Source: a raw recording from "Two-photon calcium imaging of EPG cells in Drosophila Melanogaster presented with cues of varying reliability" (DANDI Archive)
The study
The authors image EPG neurons, the head-direction (compass) cells of the Drosophila central complex, in head-fixed flies walking on an air-supported ball. They ask how the reliability of visual and wind cues shapes the head-direction signal, and how cues are combined and learned.

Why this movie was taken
It is one of many recordings, not chosen for what it shows. An adult female (fly 66, 60D05/GCaMP7f) sees a bright stripe rotating in open loop, independent of her turns; its speed, direction and position are not in the file. GCaMP7f brightens with calcium, a proxy for activity. The protocerebral bridge runs across the frame; each half maps the full circle of directions. Top: fluorescence, mean of 12 planes. Bottom: same view, rise above each pixel's 20th percentile in this clip, more smoothed; leftover brain movement also shows there, and steady signal is subtracted. 138 frames, 0 to 29.88 s, about 0.22 s apart, two volumes averaged per frame; in-plane motion corrected, fixed contrast, picture possibly mirrored. Scale not recorded. Cumulative turning on the ball (degrees): 0 at 0 s, -76 at 5 s, -217 at 10 s, -441 at 15 s, -647 at 20 s, -563 at 25 s, -639 at 27 s.

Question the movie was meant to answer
Where along the bridge are EPG neurons active, and does this change over time while the stripe rotates and the fly turns?

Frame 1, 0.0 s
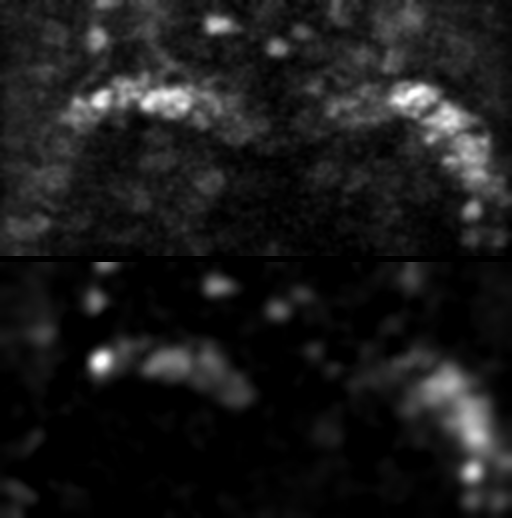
EPG neurons are the fly's compass cells. From other work, each has its dendrites in one wedge of the ellipsoid body and sends an axon to one glomerulus of the protocerebral bridge, so a single bump of activity on the ring appears as two, one per half [PMC5440168]. Local excitation and broad inhibition, attributed to Delta7 and ring neurons [PMC10353971], keep the bump compact; PEN neurons shift it as the fly turns, and visual ring neurons tie it to landmarks. Here the stripe rotates regardless of her turns, so sight and self-motion can disagree, and the bump may follow either or a compromise.

At this moment EPG axons are active in both halves. In the left-hand half as displayed (sides may be mirrored), calcium is raised from mid-arm toward the midline; in the other, it is stronger and lies in the mid-to-outer arm. This offset fits two copies of one heading, because the halves repeat the map in the same order rather than as mirror images. The inner part of the right-hand arm and the outermost left-hand arm show little rise. I would not read the compact spots at the outer arms as heading: this fly's other recording also opens with spots at the outer right arm, so the first volume probably sampled a slightly different depth. The spots above the bridge are probably EPG somata or neurites. One frame cannot show which cue is in control.

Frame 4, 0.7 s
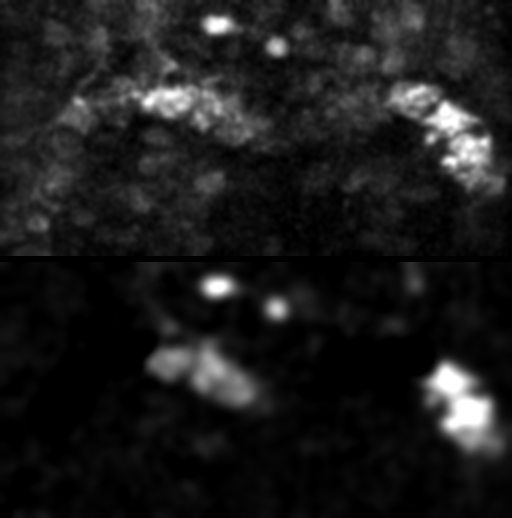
The EPG bump narrows and slides slightly along the bridge, in the same direction in both halves, as expected when the two copies of one heading estimate move together. In the left-hand half, the mid-arm glomerulus that led at 0.2 s dims while its neighbours toward the midline brighten to match or exceed it. In the right-hand half, calcium fades on the inner shoulder and concentrates in the outer glomeruli. The move is about half a glomerulus, some 20 degrees on the compass map, with inhibition probably silencing the trailing edge and GCaMP decay blurring it. She turns about 35 degrees in the first second, so asymmetric PEN drive from self-motion is fast enough to push the bump this far; the moving stripe could do so too.

The outer-arm spots disappear by 0.2 s while those above the bridge persist, so the spots and part of the early brightening probably come from the start of the scan, not from EPG activity.

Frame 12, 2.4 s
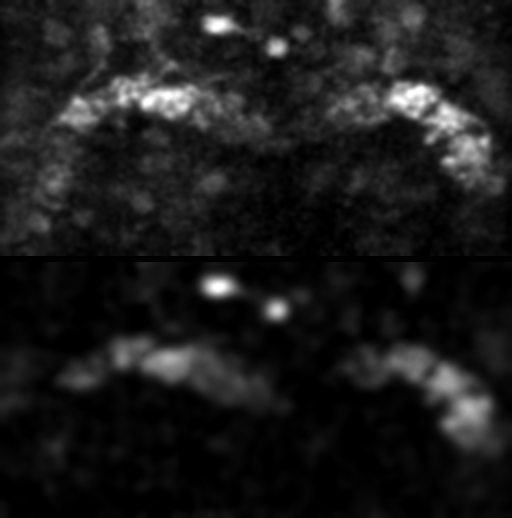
The EPG bump reverses. Until 1.5 s it still creeps the way it had been going, with calcium concentrating toward the midline in the left-hand half and in the outermost glomeruli of the right-hand half. A faint patch at the far outer end of the left-hand arm rises around 1.3 to 1.7 s and then fades, which may be the bump's edge wrapping around the circular map. From 1.7 s the left-hand mid-arm glomerulus regains the lead. By 2.4 s activity has spread into that half's outer glomeruli and the right-hand half's inner ones, while the outer right-hand glomeruli dim.

The two halves shift together while the bridge itself stays in register, so brain movement is unlikely. The final step is abrupt, and the bump becomes broad and weak. Probably newly driven EPG cells overlap with GCaMP still decaying in those just inhibited; looser inhibition is another possibility. She turns 28 degrees from 1 to 2 s in the same direction as before and then almost stops, so her net turning does not reverse with the bump. That makes the stripe or the network's own dynamics a better candidate, though a turn and counter-turn within a second would be missed.

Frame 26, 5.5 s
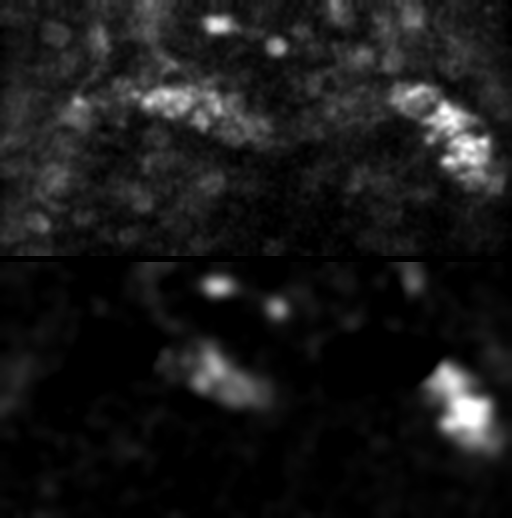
The EPG bump first continues its reversal, then swings back and sharpens. Until 3.3 s activity shifts outward in the left-hand half and inward in the right-hand half, where the outermost glomeruli fade. It is already returning at 3.5 s, and by 3.9 s it collapses into a compact patch at the left-hand mid-arm and two outer right-hand glomeruli. It holds roughly there until 5.0 s, then by 5.5 s steps toward the midline on the left and farther outward on the right, so both copies again agree.

The broad state lasted over a second, so GCaMP decay alone, favoured in my last note, is an unlikely cause; weaker inhibition or conflicting drives fit better. Renewed inhibition probably then trimmed the flanks, with recurrent excitation strengthening the winners. The baseline subtraction exaggerates this trimming, since the right-hand shoulder glomerulus stays visible in raw fluorescence.

The bump swings about 50 degrees each way between 2.4 and 3.9 s, yet she nets only about 10 degrees from 2 to 4 s. Net self-motion therefore cannot account for the swing, leaving the stripe, competing drives or brief turns that cancel. The 5.0 to 5.5 s step, about 45 degrees, is also faster than her 22 to 25 degrees per second.

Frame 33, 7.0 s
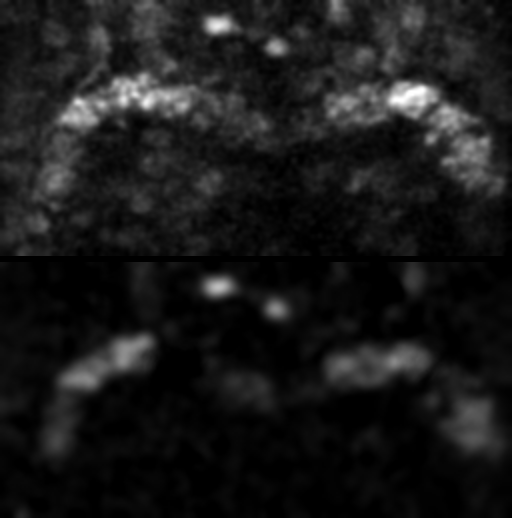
The EPG bump crosses to a distant part of the compass map within a few tenths of a second. From 5.5 to 6.1 s it drifts back, with calcium shifting outward along the left-hand arm and inward in the right-hand outer pair. By 6.5 s it has reversed and weakened, and a faint patch appears far out on the left-hand arm. At 7.0 s the outer left-hand arm and the right-hand glomeruli from near the midline to the shoulder are active, leaving dim remnants near the midline on the left and at the outermost right.

Those remnants adjoin the new activity on the circular map, the far outer left arm lights first, and the left-hand mid-arm stays quiet throughout, so the bump probably moved forward across the wrap point, though a partial jump remains possible. Probably new drive recruited cells ahead while inhibition and fading excitation silenced those behind.

She turns 44 degrees from 6 to 7 s, about one glomerulus's worth, whereas the bump moves three or more glomeruli by either route. Net turning is therefore too small to carry it, and the stripe or a switch within the network probably contributed.

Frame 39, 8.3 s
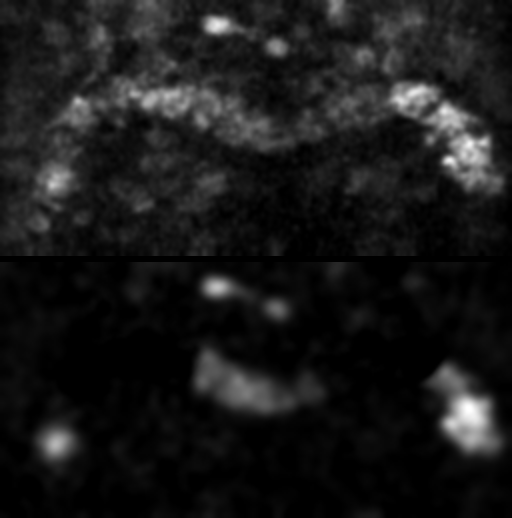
The EPG bump settles, then resumes moving the way it had been going. By 7.2 s the remnants are gone, leaving one compact copy in each half, steady through 7.4 s. From 7.6 s calcium leads toward the midline on the left and outward past the right-hand shoulder, and between 7.9 and 8.3 s the old sites give way to the left-hand glomeruli near the midline and the outer right-hand ones. The far outer left and innermost right glomeruli join in, as expected of a bump straddling the wrap point, since the two ends of each half are neighbours on the ring.

The graded handover, with the left mid-arm briefly recruited at 7.9 s, favours travel over a jump, probably by recruitment ahead and inhibition behind. The bump is now about one glomerulus beyond its 5.5 s location, having either circled the map or crossed and returned. It covers roughly three glomeruli in 0.7 s while she turns at only 30 to 38 degrees per second, and a full circuit would far exceed the roughly 100 degrees she nets from 5.5 to 8.3 s, so the stripe or network dynamics probably contribute. The right-hand outer copy is the brighter one.

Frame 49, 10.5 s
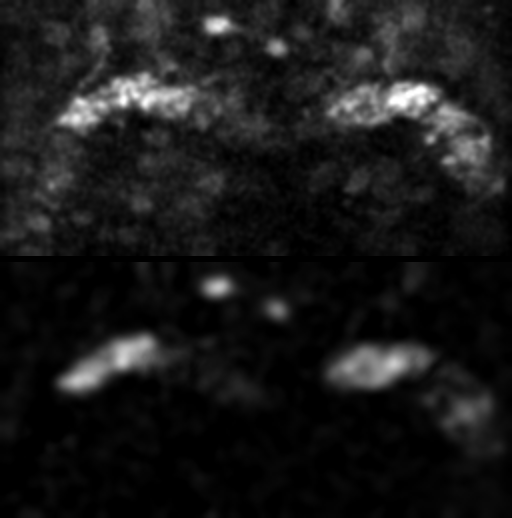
The EPG bump reverses, pauses, then takes a large step farther back. By 8.7 s calcium has shifted outward to the left-hand mid-arm and inward toward the right-hand shoulder, while the far outer left glomeruli fade by 9.8 s, so the bump has left the wrap point. It stays near there until 10.0 s, the left mid-arm brightening around 9.8 s, and spreads outward through the mid-arm at 10.3 s. By 10.5 s the outer left-hand arm and the right-hand inner-to-shoulder glomeruli are active, with dim remnants at the old sites.

The step spans two to two and a half glomeruli, roughly 90 to 110 degrees, in half a second. During the pause she barely turns, 4 degrees from 9 to 10 s; she then turns 102 degrees from 10 to 11 s, so a quick turn may have triggered the step. Yet turning of the same sign from 0 to 1.5 s went with bump movement the opposite way, so the stripe remains a candidate. Probably recurrent excitation and inhibition hold the bump until such drive wins.

The bump is back near its 7.0 s site, this time apparently through the mid-arm rather than across the wrap point.

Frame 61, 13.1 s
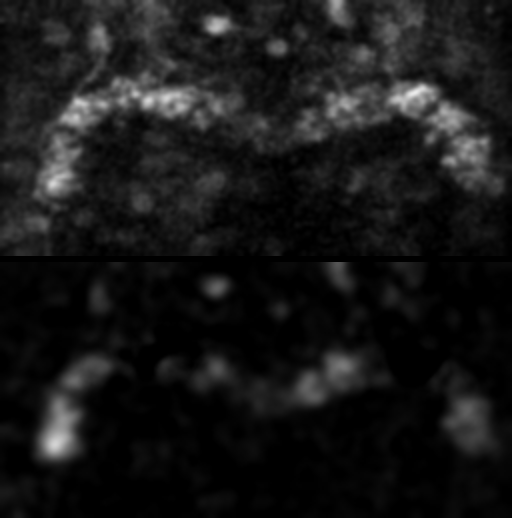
The EPG bump keeps moving the way it stepped at 10.5 s, but now by a slow, broad handover. It holds through 10.9 s, then by 11.3 s EPG cells in the far outer left-hand arm and near the midline join in while the old sites dim. The old sites recover at about 12.2 s and again at 12.9 s, alternating with the new ones. At 13.1 s the far outer left-hand glomerulus leads, matched by glomeruli near the midline on the right.

Co-activation of old and new sites for two seconds suggests competing drives with no clear winner. The bridge's total fluorescence stays at its usual level, so activity is shared among more cells rather than lost, and low overall excitation is unlikely. Weaker activity near the left midline and in the outer right fits a bump straddling the wrap point, or a second weak peak. The outer right signal has lasted since 10.5 s, so calling it a remnant was probably wrong; it suggests sustained weak drive.

The shift is about two glomeruli. She turns 102 degrees from 10 to 11 s, before most of it, but from 11 to 13 s her turns cancel to almost nothing, 32 degrees one way and 35 back. Net turning therefore does not explain the handover; the stripe could.

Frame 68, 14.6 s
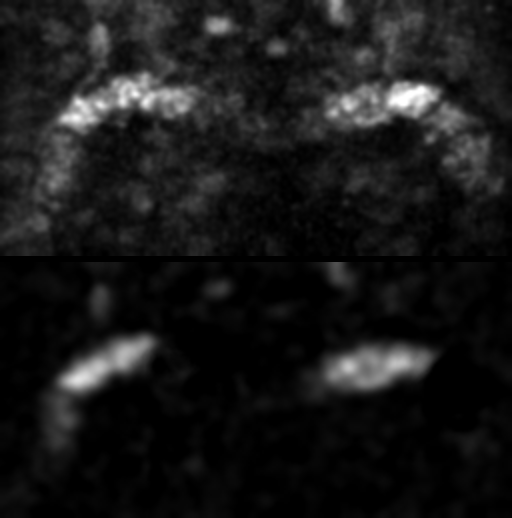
The EPG activity spreads across the wrap point, then shifts to a new part of the map and sharpens. From 13.1 to 13.5 s calcium fades near the midline on the right while the outer right-hand glomeruli take the lead; on the left the far outer end stays brightest, dimming only slightly, while glomeruli between the midline and mid-arm rise. Both copies thus lean the way they were going, so the weak peaks at 13.1 s were probably the bump's leading edge, not a separate rival.

By 14.0 s the outer left-hand arm and the right-hand inner-to-shoulder glomeruli are active instead. Faint activity persists at the far outer left and outer right, so onward travel, return across the wrap point or a jump are all possible. By 14.6 s these flanks weaken and both copies brighten, probably as recurrent excitation and inhibition settle on one heading.

The bump is again near its 10.5 s site. She turns only 17 degrees from 13 to 14 s, so the change of site by 14.0 s is not explained by her net turning. She turns 108 degrees from 14 to 15 s, and this fast turn could have helped drive the final shift of about one glomerulus from 14.0 to 14.6 s.

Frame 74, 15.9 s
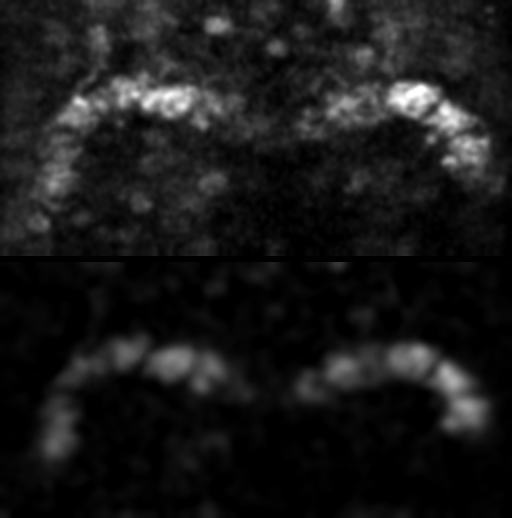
The EPG bump holds one heading for about 0.7 s, then loses its compactness as activity spreads around most of the compass map. Through 15.3 s both copies stay bright and narrow, while the flank at the far outer left-hand arm fades. From 15.5 s EPG cells nearer the midline on the left and past the right-hand shoulder join in, and by 15.9 s they lead while the old sites dim. The far outer left and innermost right glomeruli also rise; they neighbour both old and new sites on the ring, so they could be a leading edge across the wrap point or a spread backward.

Peak calcium falls as more glomeruli become active, but the bridge's total fluorescence hardly changes. Activity is thus redistributed rather than gained or lost, which fits competing drives under broad inhibition better than a general release from inhibition. She turns only 21 degrees from 15 to 16 s, far less than the 108 degrees of the second before, so the spread does not coincide with fast net turning; it may be a delayed effect of that turn, or the stripe may be pulling against it.

The process above the left-hand arm dims along with the nearby glomeruli, so it is probably a neurite of those EPG cells.

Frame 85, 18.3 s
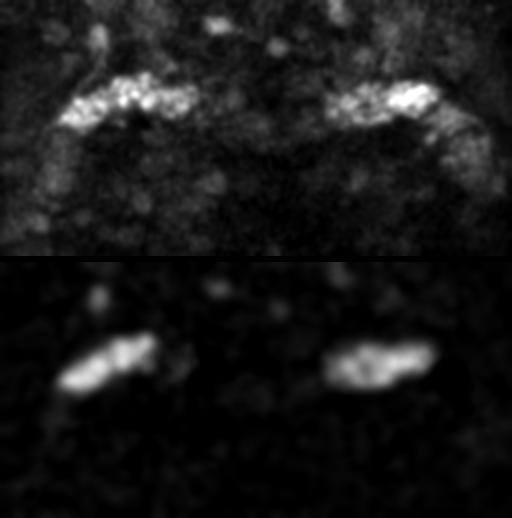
The EPG network stays undecided for about a second, then commits to one heading and soon abandons it for another. From 15.9 to 17.0 s weak activity spans most of the map while the lead alternates: at 16.4 s it returns to the outer left-hand arm and the right-hand inner-to-shoulder glomeruli, and by 17.0 s it is back near the left midline and in the outer right. Total fluorescence stays at its usual level, so competing drives dividing the same activity fit this persistence better than weak inhibition.

By 17.2 to 17.4 s the second site wins, with both copies compact and the outer right very bright. By 17.9 s activity broadens through the left mid-arm and right-hand shoulder, and at 18.3 s both copies are compact at the 14.6 s site. The filled middle and faint far outer left suggest return through the mid-arm rather than across the wrap point, though averaging could blend two states. Probably recurrent excitation and renewed inhibition sharpened each winner.

She turns only 10 degrees from 16 to 17 s, so the indecision comes during near-straight walking or standing. She then turns 58 degrees from 17 to 18 s, while the bump moves about three glomeruli, roughly 135 degrees, in 0.9 s. Her net turn is too small for that, so the stripe or network dynamics probably contribute.

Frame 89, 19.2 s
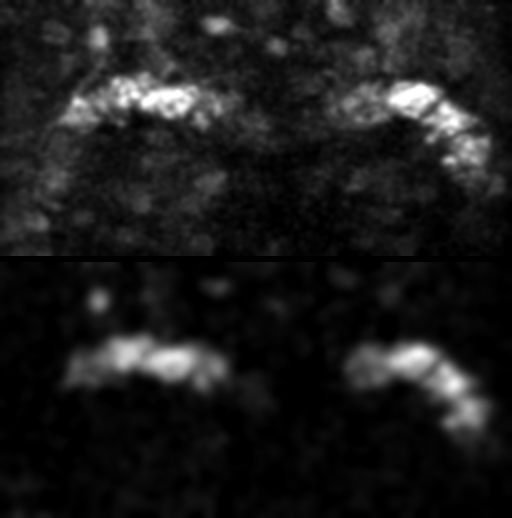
The EPG bump reverses again and travels back along the compass map, this time by clear stepwise recruitment. By 18.5 s the left-hand mid-arm glomerulus joins in. At 18.8 s calcium rises just past the right-hand shoulder, then by 19.0 s in the next glomerulus out, with the left-hand neighbour toward the midline following. By 19.2 s these are stronger while the outer left and inner right glomeruli fade.

The far outer left stays dim, so the bump is moving through the mid-arm rather than across the wrap point. It heads toward its 17.4 s site, which supports the reverse route I inferred for 17.9 s. The front advances faster than the rear clears, leaving about four active glomeruli on the right; probably local excitation recruits cells ahead while inhibition and GCaMP decay act more slowly behind.

The centre shifts about one and a half glomeruli, roughly 70 degrees, in 0.9 s. This coincides with her fastest recorded turning, 150 degrees from 18 to 19 s, so PEN neurons carrying self-motion probably drive it. The bump covers only about half that angle, so she is not integrating the turn at full gain; the stripe may be holding it back, or the turn may have begun before the bump moved.

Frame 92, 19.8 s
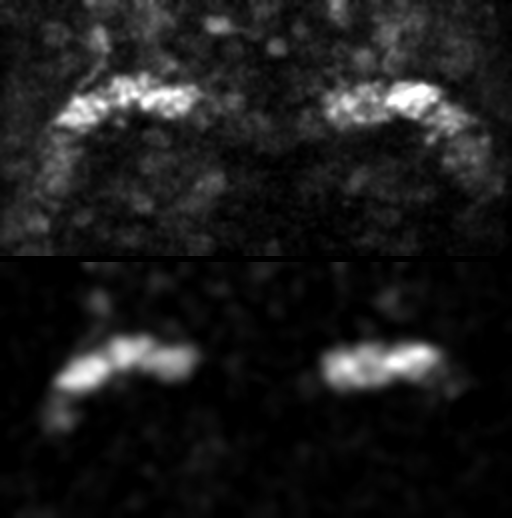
The EPG bump abandons its advance toward the 17.4 s site and moves smoothly back toward its 18.3 s site, again through the mid-arm. The outermost right-hand glomerulus fades first, mostly by 19.4 s, followed by its inner neighbour by 19.8 s, while the glomeruli closer to the midline brighten. On the left, the midline flank clears, the outer arm takes the lead and the far outer end begins to rise, so both copies agree.

Loss and gain overlap, which fits a shift rather than a jump: probably drive to one flank recruits cells while inhibition silences the other. The first glomerulus dims within about 0.2 s, so slow GCaMP decay is a weaker explanation for the broad bump at 19.2 s than I suggested. Each copy still spans about three glomeruli.

The centre moves about one and a half glomeruli, roughly 60 degrees, in 0.7 s. Her turning reverses at the same time: after 150 degrees one way from 18 to 19 s, she turns 33 degrees back from 19 to 20 s. The bump reversing with her supports self-motion drive, though it moves farther than she turns, so the stripe may add to it.

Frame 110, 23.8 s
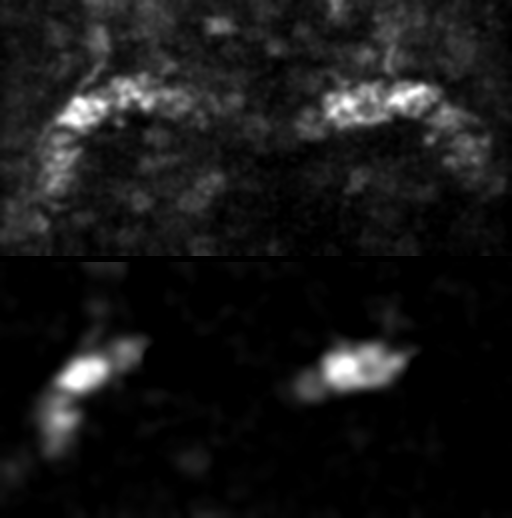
The EPG bump mostly holds near its 18.3 s site for about four seconds, wobbling by about a glomerulus. By 20.5 s it shifts outward on the left and toward the midline on the right, while weak activity extends through the left mid-arm and, past the right-hand shoulder, into the outer right. This spread clears at 20.7 s, returns from 20.9 to 21.6 s and withdraws by 21.8 s. It runs continuously along the mid-arm while the glomeruli near the left midline stay dim, so it is a broad flank on that side rather than a spread over the wrap point. Probably inhibition suppressed that flank before recurrent excitation could establish it. By 22.5 s both copies are compact and by 23.1 s brighter, then at 23.8 s they lean toward the wrap. The shoulder's apparent silence is exaggerated by subtraction, since it stays bright in raw fluorescence.

She turns back slowly, 35 degrees from 20 to 22 s, then 60 degrees from 22 to 23 s, then almost stops. The bump barely moves during the fast second, so it resists or lags her turn, and its later lean is only about 30 degrees. The stripe or the network's own stability may be holding it.

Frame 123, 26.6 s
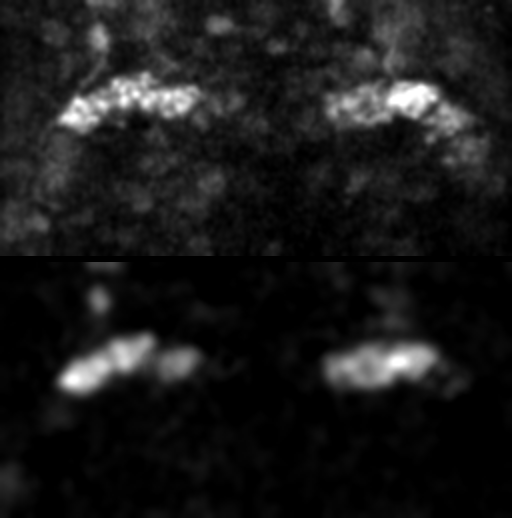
The EPG bump leans a little farther toward the wrap point, recovers, then moves back through the mid-arm by recruiting cells ahead and losing those behind. Both copies stay nearly fixed to 24.6 s and drift slightly outward on the left and toward the midline on the right by 25.1 s. From 25.1 to 25.3 s they weaken while faint activity appears in the outer right and near the left midline, with a silent mid-arm between, but this is gone by 25.7 s. Unlike the continuous flank at 21.2 s, it looks like a separate weak peak, which probably failed to outcompete the established bump. By 26.2 s the far outer left and innermost right glomeruli fade, and by 26.6 s the right-hand shoulder leads while left-hand glomeruli toward the midline join in.

Probably drive to one flank combines with local excitation there, while inhibition silences the other.

The shift is about one and a quarter glomeruli, roughly 55 degrees, in about a second. She turns only 11 degrees from 25 to 26 s, then 65 degrees from 26 to 27 s, in the same direction as at 18 to 19 s, when the bump also moved this way. Self-motion could therefore account for most of it, with the stripe still possible.

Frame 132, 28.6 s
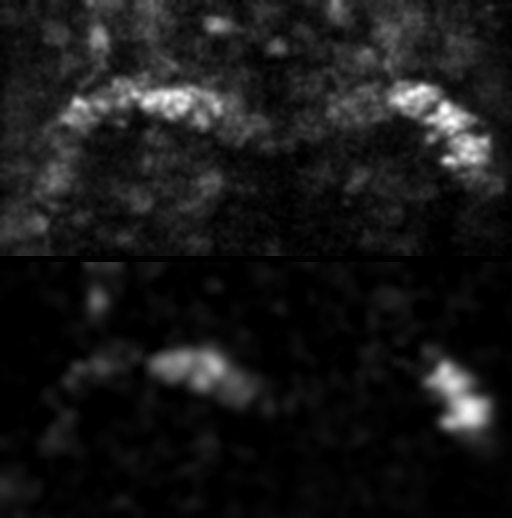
The EPG network tries one advance, retreats, then switches abruptly to a distant heading. To 27.3 s cells just past the right-hand shoulder and toward the midline on the left strengthen, but by 27.9 s they dim while the far outer left and innermost right glomeruli rise, so the move in my last note did not carry through. At 28.4 s weak activity spans most of the map, and by 28.6 s both copies are compact: two outer glomeruli on the right, very bright, and weaker ones between mid-arm and midline on the left.

Probably strong new drive briefly balanced the old bump, then recurrent excitation and inhibition picked a winner, though frame averaging may blend the two states at 28.4 s. The mid-arm is filled then while the left glomeruli next to the midline stay dim, which favours the mid-arm route over the wrap point. Subtraction exaggerates the sharpness, since the right shoulder stays bright in raw fluorescence.

The shift spans perhaps three glomeruli, roughly 135 degrees, in 0.7 s. Her turning of 65 degrees from 26 to 27 s fits the first advance, but no turning is given after 27 s, so a fast turn or the stripe could be responsible for the switch.

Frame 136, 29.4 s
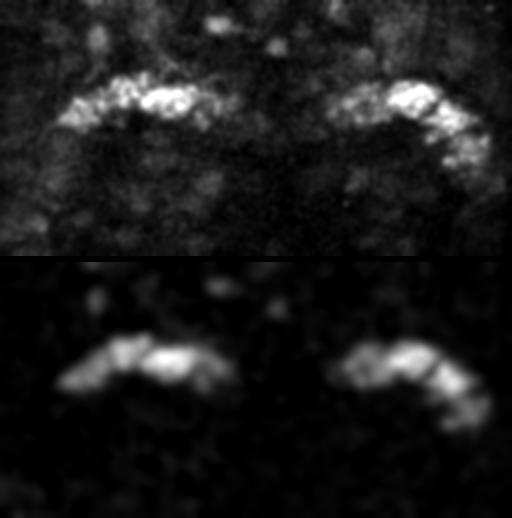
The EPG bump briefly holds its new heading, then travels back through the mid-arm by stepwise recruitment. Both copies stay compact at 28.8 s, with the outer right-hand pair brightening. By 29.0 s the right-hand shoulder glomerulus joins in, and by 29.2 s its neighbour toward the midline follows while the outermost one starts to dim. By 29.4 s the shoulder and the glomerulus just outside it lead on the right; on the left, the outer arm has lit up and the midline flank has faded, so both copies agree.

Each copy spans about four glomeruli but stays bright, unlike the weak spread at 28.4 s, so this looks like travel rather than indecision. Probably drive to one flank, helped by local excitation, recruits cells before inhibition and GCaMP decay clear the rear. The far outer left stays dim, arguing against a route across the wrap point.

The centre shifts perhaps one to one and a half glomeruli, roughly 45 to 70 degrees, in 0.6 s. Without turning or stripe data here, the cause stays open.

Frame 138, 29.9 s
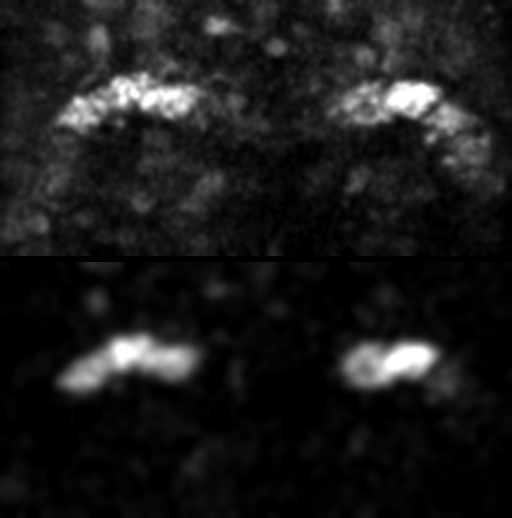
The EPG bump slows on its return through the mid-arm and sharpens again, stopping just short of its 18.3 s site and closer to where it stood at 18.8 s. By 29.7 s the outermost right-hand glomerulus has mostly gone quiet and its inner neighbour has dimmed sharply, with only a trace left at 29.9 s, while the shoulder brightens strongly. On the left, the midline flank clears, the mid-arm glomerulus loses the lead and the next one outward takes over, so both copies still agree.

Clearing the rear now outpaces recruitment ahead, which supports travel over indecision in the broad 29.4 s state. Probably inhibition driven by the strengthened EPG cells silences the rear as its excitatory drive falls away, with GCaMP decay adding a short lag. The outer right remains visible in raw fluorescence, so subtraction exaggerates its silence.

The centre shifts by only about half a glomerulus, roughly 20 degrees, in half a second. Across the clip the two copies moved together and the bump repeatedly returned to this part of the map, but without stripe position neither cue can be given control.

